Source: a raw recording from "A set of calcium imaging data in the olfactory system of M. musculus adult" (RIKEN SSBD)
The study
In vivo two-photon GCaMP imaging of sensory neurons, their axon terminals in glomeruli, and mitral/tufted cells, comparing activity during nasal airflow and during odors at several dilutions.

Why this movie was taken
It is one of many odor recordings and was not chosen for what it shows. A living, tracheotomized adult mouse, with artificial sniffing (inferred, one cycle per 0.6 s), is given methyl benzoate (1:100, from the file name). GCaMP3 reports calcium in mitral/tufted cells, inferred to be dendrites in glomeruli. Both panels show the same 509 x 509 µm field. Left: fluorescence in gray. Right: dF/F against the mean of 48-53 s; black no change, red +30%, yellow +80%, white +150% or more, blue -25%, cyan -50%. There are 88 frames, 0.429 s apart (3-frame running mean), from 39.9 to 77.3 s of an 81 s recording. Stimulus times were not recorded; onset near 55 s is inferred from other trials, and the offset is unknown. Motion and bleaching are uncorrected, detector offset is not subtracted, and single sniffs cannot be resolved, so flicker or banding may be aliasing.

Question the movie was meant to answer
Does mitral/tufted calcium change around the odor period and, if so, where, when and in which direction?

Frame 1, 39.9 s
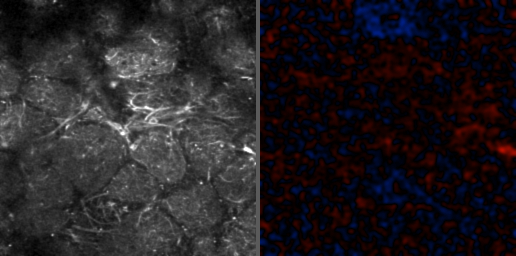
Mitral and tufted cells, the output neurons of the olfactory bulb, fill this field with their dendrites. Each rounded, finely textured domain, roughly 60-120 µm across, is probably a glomerulus packed with their apical tufts, and the brighter strands running between domains are probably dendrites at its borders. From other work, sensory axons expressing one receptor type converge on each glomerulus and release glutamate onto the tufts. Periglomerular and short-axon cells shape that input locally, and granule cells inhibit the output neurons deeper in the bulb. Airflow alone can drive this circuit, so artificial sniffing sets an active baseline. Methyl benzoate should test which glomeruli are excited above it or suppressed below it, since GCaMP3 can report a calcium fall only where resting calcium is appreciable.

About 15 s before the inferred odor onset, most glomeruli sit near their 48-53 s reference, with only weak, patchy deviations. One dim domain at the field's edge is modestly below reference, while a bright process at another edge and the neuropil beside it are above. These may reflect spontaneous or airflow-driven fluctuation, though slight tissue movement could mimic a change at so sharp a process. No coordinated response is visible, and resting fluorescence alone does not rank the glomeruli by activity.

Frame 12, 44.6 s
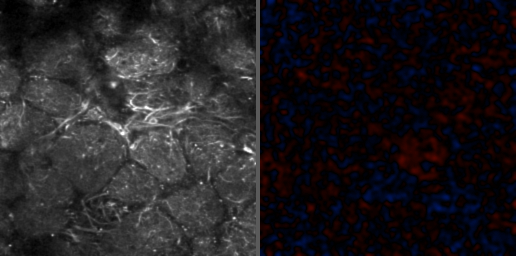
The mitral and tufted cells are still fluctuating around their airflow baseline, with no lasting change across the field about 10 s before the inferred odor onset. The dim edge domain that was below reference at 39.9 s is back near it within a second, so that dip gives no evidence of sustained suppression. The bright edge process fades, then briefly reappears near 43.8 s, which fits intermittent activity or small tissue shifts equally well.

Several neighbouring glomeruli drift weakly below reference from about 41.6 to 43.8 s. By 44.6 s, the tufts of the rounded glomerulus just beside the central dendrite bundle are weakly above it. That rise fills the glomerulus rather than tracing its edges, so shared input to its output neurons, spontaneous or airflow-driven, is a reasonable guess. Yet it is small and newly arrived, and sniff aliasing could produce it. Such pre-odor swings set the level a methyl benzoate response must exceed.

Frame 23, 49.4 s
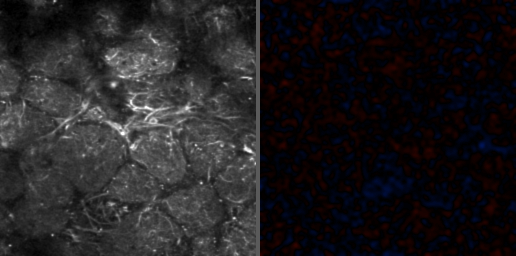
Individual glomeruli are rising and falling on their own schedules, still several seconds before the inferred odor onset. Mitral/tufted dendrites in the rounded glomerulus beside the central bundle reach their weak peak near 45.5 s and are close to reference by 46.3 s. The smaller glomerulus next to it, below reference as that neighbour rises, is weakly above at 46.3-46.8 s and below again by 48.5-49.4 s. A corner glomerulus brightens most clearly near 46.8 s, then fades by 48.5 s.

These changes follow glomerular outlines at different times, which makes field-wide movement a poor sole explanation. Each glomerulus's output neurons probably share fluctuating input, spontaneous or airflow-driven. Lateral inhibition could oppose the neighbours, but nothing here tests it, and aliased sniff responses of differing phase remain possible. Temporal smoothing blurs the exact order.

The field's quietness by 49.4 s is partly built in, because this frame lies within the reference window.

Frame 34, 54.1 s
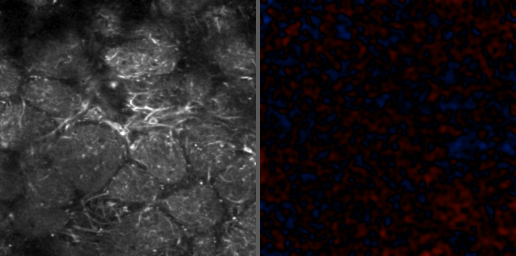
Mitral and tufted cells are still producing brief, glomerulus-specific fluctuations, with no sustained response just before the inferred odor onset. The smaller glomerulus below reference at 49.4 s shows the clearest swing: its tufts rise weakly above reference by 51.1 s and lose that excess by 51.9 s. The signal fills the domain, so its output neurons probably share a short burst of spontaneous or airflow-driven input. A thin process near the field edge reverses sign with it, but movement could do that to so fine a structure. This rise lies inside the reference window, so it slightly raises that glomerulus's own baseline.

By 54.1 s, dendrites in a rounded glomerulus nearer the field's edge are weakly above reference, while part of a neighboring glomerulus is weakly below. These changes resemble the earlier fluctuations in size, so neither early odor excitation nor lateral inhibition can be claimed unless they persist or grow.

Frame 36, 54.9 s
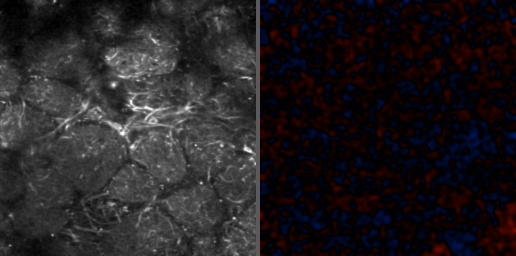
Mitral and tufted cells in a corner glomerulus are weakly active close to the inferred odor onset, but no more strongly than in earlier pre-odor swings. Their tufts are faintly above reference at 54.1 s, reach about +5% at 54.5 s and hold near +4% at 54.9 s, filling much of the visible part of the glomerulus. A small patch at the field's edge nearby is raised to about +8%, while the domain between them dips weakly. Growing receptor-neuron input could explain the rise, but the same corner reached about +6% near 46.8 s without any odor response following, and temporal smoothing blurs the true start, so this is not yet evidence that odor has arrived.

The rounded glomerulus that was weakly above reference at 54.1 s holds to 54.5 s and then largely fades, so it behaves like another baseline fluctuation. The neighboring glomerulus stays weakly below reference, near -3%, and its deficit spreads more diffusely. Reduced airflow drive or lateral inhibition could produce that, but the deficit predates the corner rise, so that rise probably did not start it.

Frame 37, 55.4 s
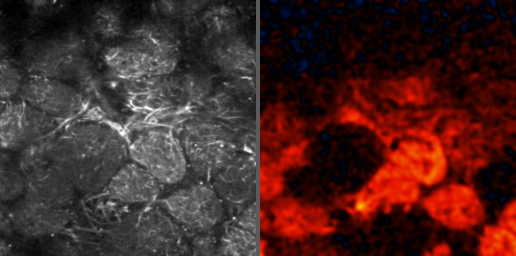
Methyl benzoate has most likely reached the nose: mitral and tufted cells across many glomeruli are excited together, in one frame step, far beyond any earlier fluctuation. Tufts brighten most in two adjoining glomeruli beside the largest one, in the next domain toward the corner, and in the corner glomerulus. Their outlines brighten in raw fluorescence without obvious displacement, so calcium entry explains this better than movement. Convergent receptor-neuron glutamate release probably drives it; temporal averaging blurs the onset and may dilute its size.

The largest glomerulus stays near reference while its neighbors rise, as do the resting-bright upper glomerulus and a domain at the side edge. That selectivity fits receptor-specific input, though local inhibition could hold them down; none shows clear suppression. Weaker signal between domains may include out-of-focus dendrites. The diffuse deficit at 54.9 s has reversed to a slight rise, so it was not sustained inhibition. The corner's earlier rise may have been onset or coincidence.

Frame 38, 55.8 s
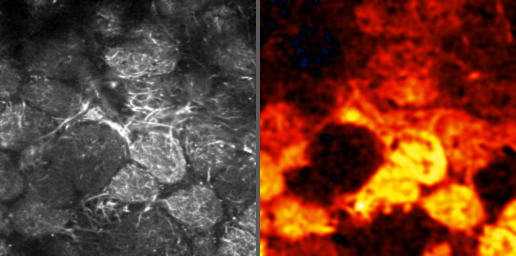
The mitral and tufted cells' odor response is strengthening fast and keeps its map. Tufts in the glomeruli that led at 55.4 s roughly double their rise, from about +30-35% to near +75%, and the left and lower-left domains climb with them, from about +25% to nearly +60%. Part of this climb is the three-frame averaging spreading out a steeper onset, so it need not mean slowly growing input. Border dendrites rise too: the junction above the largest glomerulus reaches about +80%, and the brightest spot in the tangle below reaches about +140%. Spikes spreading back through dendrites could do this, as seen in other work.

The resting-bright upper glomerulus, near reference earlier, now joins weakly at about +20%, as do more of the glomeruli around it. Weaker receptor input or lateral excitation could recruit them, and out-of-focus dendrites may add. The largest glomerulus, the side-edge domain and one at the bottom still stay within about 5% of reference. With bright neighbors, that argues against a uniform field-wide artifact, but it does not separate absent input from excitation balanced by inhibition.

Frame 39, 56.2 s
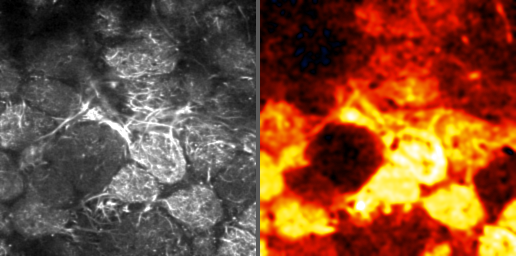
Mitral and tufted cells keep loading calcium in the same glomeruli: tufts in the two adjoining leaders climb from near +75% to about +110%, and domains to the left and right of the largest glomerulus also strengthen. The rise over 55.4, 55.8 and 56.2 s is roughly even, as a sudden step smeared by the three-frame average would look, so the underlying onset may be abrupt. Only a climb beyond this frame would clearly show continued build-up.

The border junction now nears +150% at its brightest, and the tangle spot reaches at least that. Rounded knobs, roughly cell-body sized, also brighten beneath the lower leading glomerulus; they may be external tufted cell bodies, which would fit firing cells rather than tuft input alone.

The weakly recruited upper glomeruli barely change, suggesting weaker drive. The largest glomerulus's core stays near reference. The bottom domain, the side-edge glomerulus and the domain beside the largest glomerulus, all flat before, rise to about +12-15%; weak input or out-of-focus light from bright neighbors could explain that. Clear suppression is still absent.

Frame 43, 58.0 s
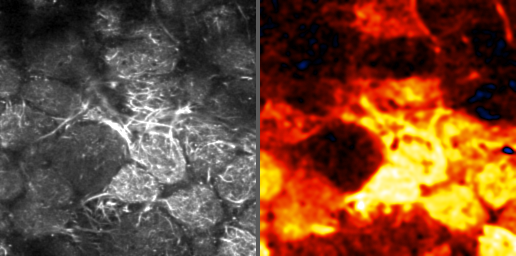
The mitral and tufted cells' odor map is being reshaped as different glomeruli follow different time courses. Tufts in the side-edge glomerulus, still only about +20% at 56.7 s when the leaders are at their height, climb steeply from then to near +80% by 58.0 s, so their early quiet was delay rather than absent excitation. The domain beside the largest glomerulus also rises late, to about +33%. These lags exceed what the frame averaging can create; slowly building receptor input or release from early inhibition could cause them.

Elsewhere the response is transient. The border junction and left domains decline after about 56.7 s, the bottom domain peaks near +30% at 57.1 s and is already falling, and the resting-bright upper glomerulus is back near reference by 57.5-58.0 s. Their neighbors stay bright, so receptor adaptation or local inhibition is likelier than odor leaving. The leaders also part: the upper one peaks near +120% at 56.7 s and falls to just under +100%, while the lower one peaks a frame later near +130% and holds above +120%.

Patches of the dim upper-right neuropil dip below reference by 58.0 s, the first candidate suppression. Lateral inhibition is plausible, but low signal and slight movement remain alternatives. The largest glomerulus stays near reference, at about +6%.

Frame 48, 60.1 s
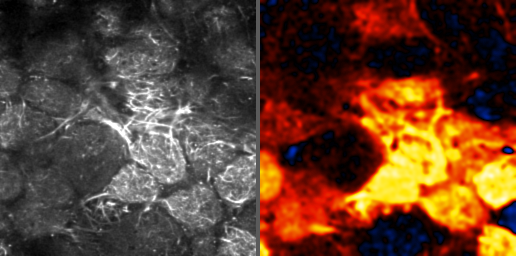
Some mitral and tufted cells are now being pushed below their airflow baseline while others stay strongly excited. Tufts in the bottom domain, excited to about +30% three seconds ago, pass through reference at about 59.2-59.7 s and are just below it by 60.1 s. The upper-right deficit enlarges, and a spot roughly the size of a cell body in the small domain beside the largest glomerulus swings from strong early excitation, about +70% around it at 56.2 s, to below reference. Lateral inhibition that outlasts or builds after early excitation could do this; so could odor suppression of airflow-driven receptor-neuron activity. The resting-bright upper glomerulus only returns to reference, and the largest one and the quiet upper-left one stay slightly above it, so unresponsive areas are not sinking together as a field-wide focus or blood-volume change would predict.

Excitation is also shrinking unevenly. The upper leader eases to about +85-90% and the lower to about +95%, and left and lower-left domains fall further, while the late-rising side-edge glomerulus goes on climbing to a peak near +104% at 59.2 s and is still near +100%. Glomerulus-specific adaptation or inhibition fits better than simple odor removal.

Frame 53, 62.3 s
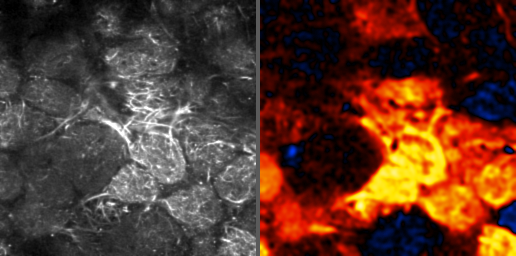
Excited mitral and tufted cells are losing calcium at different rates, while the suppressed group slowly deepens. Tufts in the side-edge glomerulus, the last strongly excited one to start, are now the fastest to fade: they fall steadily from near +100% at 60.1 s to about +75% at 61.4 s and +55% by 62.3 s, whereas the two adjoining leaders ease only to about +75% and +85%. The weaker late riser beside the largest glomerulus has also passed its peak and is nearly back at reference. A late start and an early decline in the same glomerulus fit a drive of its own, with receptor adaptation or growing inhibition likely; the odor offset is unknown, and odor leaving low-sensitivity receptors first could also stagger the decay.

The bottom domain's deficit becomes deeper and more continuous, though it averages only about -3%, and the upper-right one enlarges. The core of the largest glomerulus stays near reference, which weakens bleaching or a uniform blood-volume change as the sole cause and strengthens the case for local suppression. Whether inhibition within the bulb or reduced receptor-neuron input produces it cannot be told here. The sharpest deficit remains the small spot beside the largest glomerulus, near -20% at its center, where the surrounding domain was strongly excited at odor onset.

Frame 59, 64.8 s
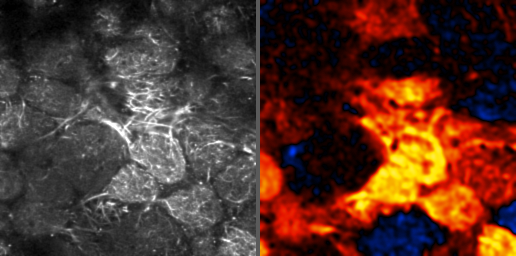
Mitral and tufted cells in the side-edge glomerulus are losing most of their excitation. Their tufts fall from about +55% at 62.3 s to a little over +20% by 64.8 s, and the fall is steepest before 64.0 s. The glomerulus dims in raw fluorescence while its outline stays put, so movement is an unlikely cause. The adjoining leaders stay high, easing only slightly, and the corner glomerulus remains strong near +70%. GCaMP3's own decay is a fraction of a second in isolated protein at body temperature (PMC4630588), too fast to explain a fall that began near 60 s. This glomerulus's drive is more likely fading through receptor adaptation or local inhibition; with prolonged odor, adaptation at the receptor neurons has been found to account for weakened glomerular responses (PMC4585128). Odor clearing from a less sensitive receptor remains possible.

The bottom domain's deficit becomes more uniform while bright glomeruli beside it persist, so its suppression does not need the whole odor map to collapse. The largest glomerulus still sits near reference, and the deficit in the domain beside it spreads slightly without entering the core.

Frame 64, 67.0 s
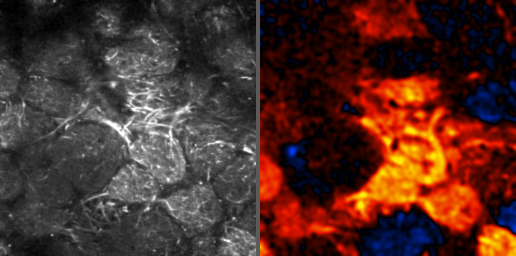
Mitral and tufted cells in the side-edge glomerulus are finishing their response well before their neighbors. Their tufts fall from a little over +20% to roughly +12% by 66.1 s, then nearly level off, still slightly above reference. A dendrite along that glomerulus's upper border stays clearly raised, so it may belong to cells fed by another, still active glomerulus, although that connection cannot be traced here.

The two adjoining leaders decline gradually, from about +70% to about +55-60%, and the corner glomerulus and the domain next to it lose a similar share of their excitation. With small steps and no sharp drop, odor offset cannot be placed in this interval; a parallel slow decline fits gradual receptor adaptation better than inhibition restricted to one glomerulus, though slow odor clearance would look alike.

The bottom glomerulus stays suppressed at about -5%, and the upper-right deficit fluctuates in extent without clear net change. Both persist beside glomeruli that are still excited, so suppression and excitation coexist through the end of this interval.

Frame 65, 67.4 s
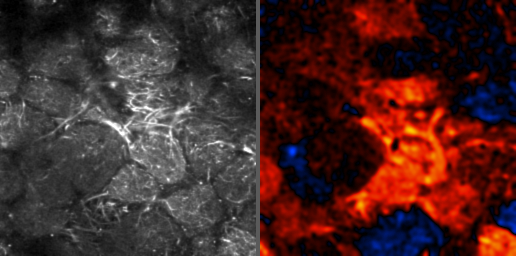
Mitral and tufted cells in the glomeruli that were still excited are now losing calcium together, the first shared, abrupt fall of the response and probably the start of odor offset. In one frame step, tufts in the two adjoining leaders drop from about +55-60% to about +35%. The domain toward the corner halves from about +40% to +20%, and the corner and left-edge glomeruli fall with them, each faster than in any step of the preceding slow decline. Their outlines stay put, so movement is unlikely. A common loss of receptor-neuron glutamate release explains this better than the earlier staggered adaptation, although a sudden rise in shared inhibition remains possible. GCaMP3 decay and frame averaging blur the true start.

Some border dendrites and a spot in the tangle fall too but remain above the nearby tufts, perhaps because they started higher.

The bottom and upper-right domains stay suppressed, with no rebound yet, and the deficit in the domain beside the largest glomerulus spreads slightly. Suppression may outlast the drive or simply recover slowly; a small focus or blood-volume change could still contribute.

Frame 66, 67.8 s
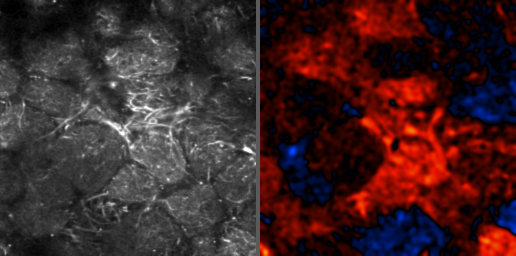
Mitral and tufted cells keep losing calcium together, which strengthens the case that odor drive has ended or dropped sharply. Tufts in the two adjoining leaders fall from about +35% to about +22-25%. The domain toward the corner drops to about +9%, and the corner and left-edge glomeruli fall too. This second step is of the same order as the last, much as a sudden loss of input would look when spread over three averaged frames, so the fall need not be finished. Border dendrites fall in parallel but stay above the tufts.

One glomerular region in the upper left goes the other way, rising from about +9% to +16% while its neighbor at the top edge holds. Release from inhibition or an odor-off response could raise it, but one frame cannot separate these from a spontaneous or aliased sniff fluctuation.

The bottom and upper-right domains remain suppressed, the latter clearly broader. Their calcium has therefore not recovered as excitation falls, so lingering inhibition or slow recovery remains plausible.

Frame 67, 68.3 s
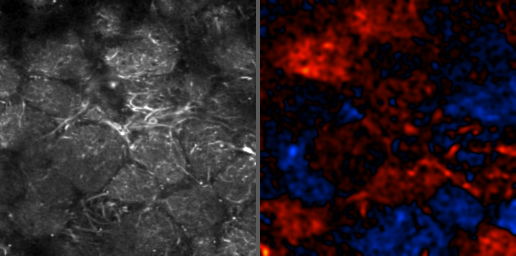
Mitral and tufted cells in the leading glomeruli have now lost nearly all their odor excitation, and one neighbor has swung below its airflow baseline. Tufts in the upper leader fall from about +25% to near reference, and those in the lower leader to roughly +10%. The domain toward the corner drops from weakly raised to about -7% across its whole outline. Post-excitatory inhibition could cause that undershoot, as could reduced airflow drive from adapted receptor neurons. Three comparable downward steps since 67.0 s are what a nearly abrupt loss of drive would give after three-frame averaging, with uneven odor clearance or sniff aliasing possibly adding.

The upper-left glomerulus keeps rising, to about +20% across its tufts, and nearer +30% in its brightest parts. This makes a local odor-off response or release from inhibition likelier than a one-frame flicker; neurons beside glomeruli that respond specifically to odor offset are known from other work (PMC3578271). The lower-left domain stops falling near +12%, and the corner glomerulus continues down to below +20%. Thin border dendrites outlast nearby tufts. The bottom domain remains suppressed without rebound, and the upper-right deficit spreads widely.

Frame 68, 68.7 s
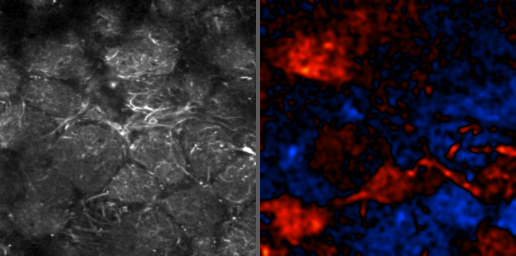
The mitral and tufted cells' after-odor map is splitting into suppressed and still-active glomeruli. Tufts in the upper leader settle at reference, and the domain toward the corner sinks further, to about -12% across its whole outline, so its undershoot was not a one-frame flicker. The lower leader stops falling and edges up from about +9% to +12%, while the small glomerulus beside it and the corner glomerulus keep fading. Adjacent glomeruli parting this way fits glomerulus-specific input or inhibition better than GCaMP3 decay alone.

The upper-left glomerulus levels off near +20% while its top-edge neighbor fades toward reference. The lower-left domain rises again, from about +12% to nearly +20%, making a local odor-off response or release from inhibition more credible there, though sniff aliasing remains possible.

Border dendrites stay raised above sunken tufts, perhaps through slower calcium clearance or input from elsewhere; small shifts could mimic this in such fine processes. The upper-right deficit broadens, and the bottom domain shows no rebound.

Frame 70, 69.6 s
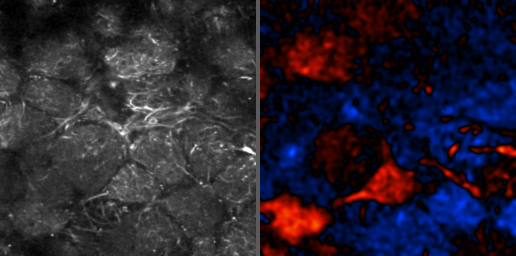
Mitral and tufted cells in the lower leader are regaining calcium after their abrupt fall. Their tufts climb from about +12% to +18% by 69.1 s and hold there, filling the glomerulus and the tapered process leaving it toward the tangle. Slow GCaMP3 decay cannot produce a rise, so renewed input or release from inhibition is likelier, although aliased sniff responses could contribute. The upper leader, which shared the odor response, sits slightly below reference, so the two now differ in sign.

The lower-left domain also strengthens, to about +25-30%, while the upper-left glomerulus fades from about +20% to near +13%. Its after-odor excitation was therefore transient and ran on a different schedule, which argues against one field-wide rebound. The corner glomerulus and the small one beside the lower leader return to about reference or slightly below, and part of the border dendrite between the leaders loses its excess.

The bottom domain and the domain toward the corner stay suppressed. The largest glomerulus is only weakly raised across part of its core, too little to call a response.

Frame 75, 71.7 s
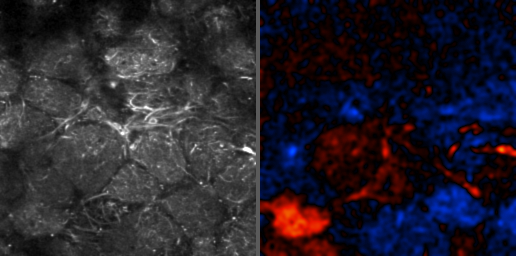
Mitral and tufted cells in the largest glomerulus, near reference through the odor, now carry a weak but coherent calcium rise. By 70.4 s it fills nearly the whole rounded outline at about +6%, then holds near +5% to 71.7 s. Its spread and persistence suggest a weak late response, and it exceeds this glomerulus's own pre-odor swings, which stayed within about 1%. Yet it is no larger than the small early rise it showed when its neighbors were brightest. Release from inhibition or a slow airflow-driven fluctuation could produce it.

The lower leader's renewed excitation was brief: its tufts peak near +19% at 70.0 s and fall to about +6%, mostly after 70.4 s, while a thin process along its border with the largest glomerulus stays raised. The upper leader drifts back to reference, and the upper-left glomerulus nearly finishes fading. The lower-left domain instead peaks near +30-35% around 70.8 s and declines only slightly, so after-odor activity remains glomerulus-specific.

The bottom domain, the domain toward the corner and the upper-right neuropil stay suppressed, consistent with lingering inhibition or reduced airflow drive, though focus drift remains possible.

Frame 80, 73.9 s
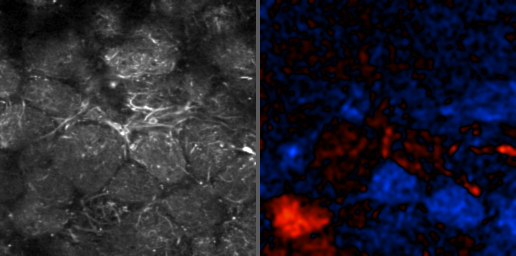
Mitral and tufted cells in the lower leading glomerulus have swung from after-odor excitation to below their airflow baseline. Their tufts slip from about +6% to just below reference by 72.6 s, then sink to roughly -12% by 73.9 s, filling the glomerulus out to its borders. The raw fluorescence dims in place, so movement is unlikely. A decaying GCaMP3 signal would settle at baseline, so the undershoot needs reduced drive: delayed local inhibition, adapted receptor neurons responding less to airflow, or calcium-activated potassium currents after heavy firing.

The domain toward the corner, which undershot about five seconds earlier, remains suppressed at a steady -13%, whereas the upper leader stays near reference. Strong excitation therefore does not lead to one fixed aftereffect.

The bottom domain's deficit eases slightly as the lower leader falls, which argues against a shared focus drift. The largest glomerulus's weak rise becomes patchier and falls to about +3%, while the lower-left domain stays excited but declines from about +30% to the low twenties.

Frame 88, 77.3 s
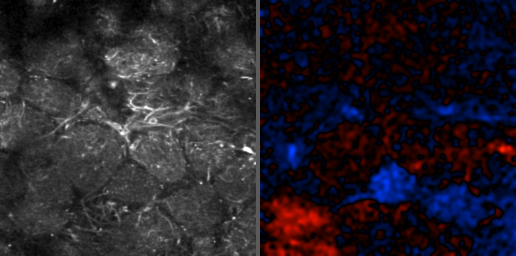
Mitral and tufted cells are recovering from suppression glomerulus by glomerulus. Tufts in the bottom domain reach about reference by 75.2-76.0 s without a clear overshoot, and the resting-bright upper glomerulus sits at reference or faintly above. The upper-right deficit shrinks toward a narrow band, and the domain toward the corner eases slightly, from about -13% to -10%. The lower leader stays near -15%, so its later undershoot is sustained. Such separate recoveries fit inhibition or airflow drive resetting locally, and progressive bleaching would not reverse this way, though focus drift may contribute at the edges. The spot beside the largest glomerulus, suppressed since about 60 s, shows no recovery.

The glomerulus across the upper leader from the largest one gains a weak rise, filling much of it by 76.9 s but slightly patchier by 77.3 s. The largest one's rise strengthens near 76.0 s, then weakens; both stay at about +6% or less.

The lower-left domain keeps declining but is still about +15-20%, ten seconds after the shared fall. Probable odor removal has therefore not restored the whole network's airflow baseline when this record ends.

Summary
Mitral and tufted cells receive receptor-specific input in glomeruli, while local interneurons adjust their output. From 39.9 to 54.9 s, their dendrites fluctuate by a few percent around an airflow baseline. At 55.4 s, many glomeruli rise together by about 30%, and by 56.2 s two adjoining leaders reach about +110%. The side-edge glomerulus climbs nearly two seconds later, peaks near +104% at 59.2 s, and is also the first strongly excited one to fade, while the largest stays near reference. From 58 to 67 s, responses decline at different rates; the bottom domain, first excited to about +30%, and the upper-right neuropil fall slightly below baseline. A shared fall from 67.4 to 68.3 s probably marks odor offset. Aftereffects then diverge: some glomeruli undershoot, the upper-left one rises briefly, and the lower-left domain stays raised, though declining, to 77.3 s.

Tissue movement is a limited concern. The field shifts sideways by about half a micrometer during the odor and does not fully shift back, which can create false signals along fine bright processes. Fine structure in the weakly responding resting-bright glomerulus barely changes, and the small bright body stays equally bright, so the record gives no clear sign of a focus shift that reverses at the shared fall. A bright edge process dims from about 56 to 63 s, so slight local depth change cannot be excluded.

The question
The movie largely answers this. Calcium rises strongly but selectively in glomerular tufts at 55.4-56.2 s, and two further methyl benzoate trials in the same field give the same map, with onset within about 0.2 s and the shared fall about 12 s after it. Decreases are also real but small: the bottom domain reaches about -10%, and the lower leader and the domain toward the corner about -14%. The after-odor maps of the three trials match closely (correlations 0.92-0.97), whereas their pre-odor fluctuations do not match at all, so spontaneous change or random drift cannot explain the main events. Stimulus-locked movement or blood-volume change could still add to weak deficits. Onset is inferred and offset unknown, and without a blank trial a response to switching airflow cannot be separated from one to the odor. Calcium alone cannot identify the inhibitory mechanism.

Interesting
1. Activity after the shared fall: the upper-left glomerulus, silent during the odor, rises to about +20% near 68.5 s; the lower-left domain dips to about +11%, climbs to about +30% near 70.8 s and is still about +15% at 77.3 s. Both recur in the two other trials, so I am confident of the rises, less of their cause: an off response or release from inhibition. Logged valve times, varied odor duration and receptor-terminal imaging would test it.

2. Different undershoots: the domain toward the corner falls below reference at about 68 s, the lower leader only after about 72 s following a brief rebound to +19%, while the upper leader barely dips. The order holds in all three trials. This suggests glomerulus-specific inhibition or adaptation; confidence is high for timing, low for mechanism. Local GABA-receptor block with simultaneous terminal imaging could separate them.

3. Delayed recruitment: the side-edge glomerulus reaches half its peak about 1.8 s after the leaders, and 1.7 s after them in the other trials. Slow receptor input or early inhibition could delay it. I am confident of the lag, which exceeds frame averaging, but not its origin. Faster sniff-locked imaging across concentrations would test it.

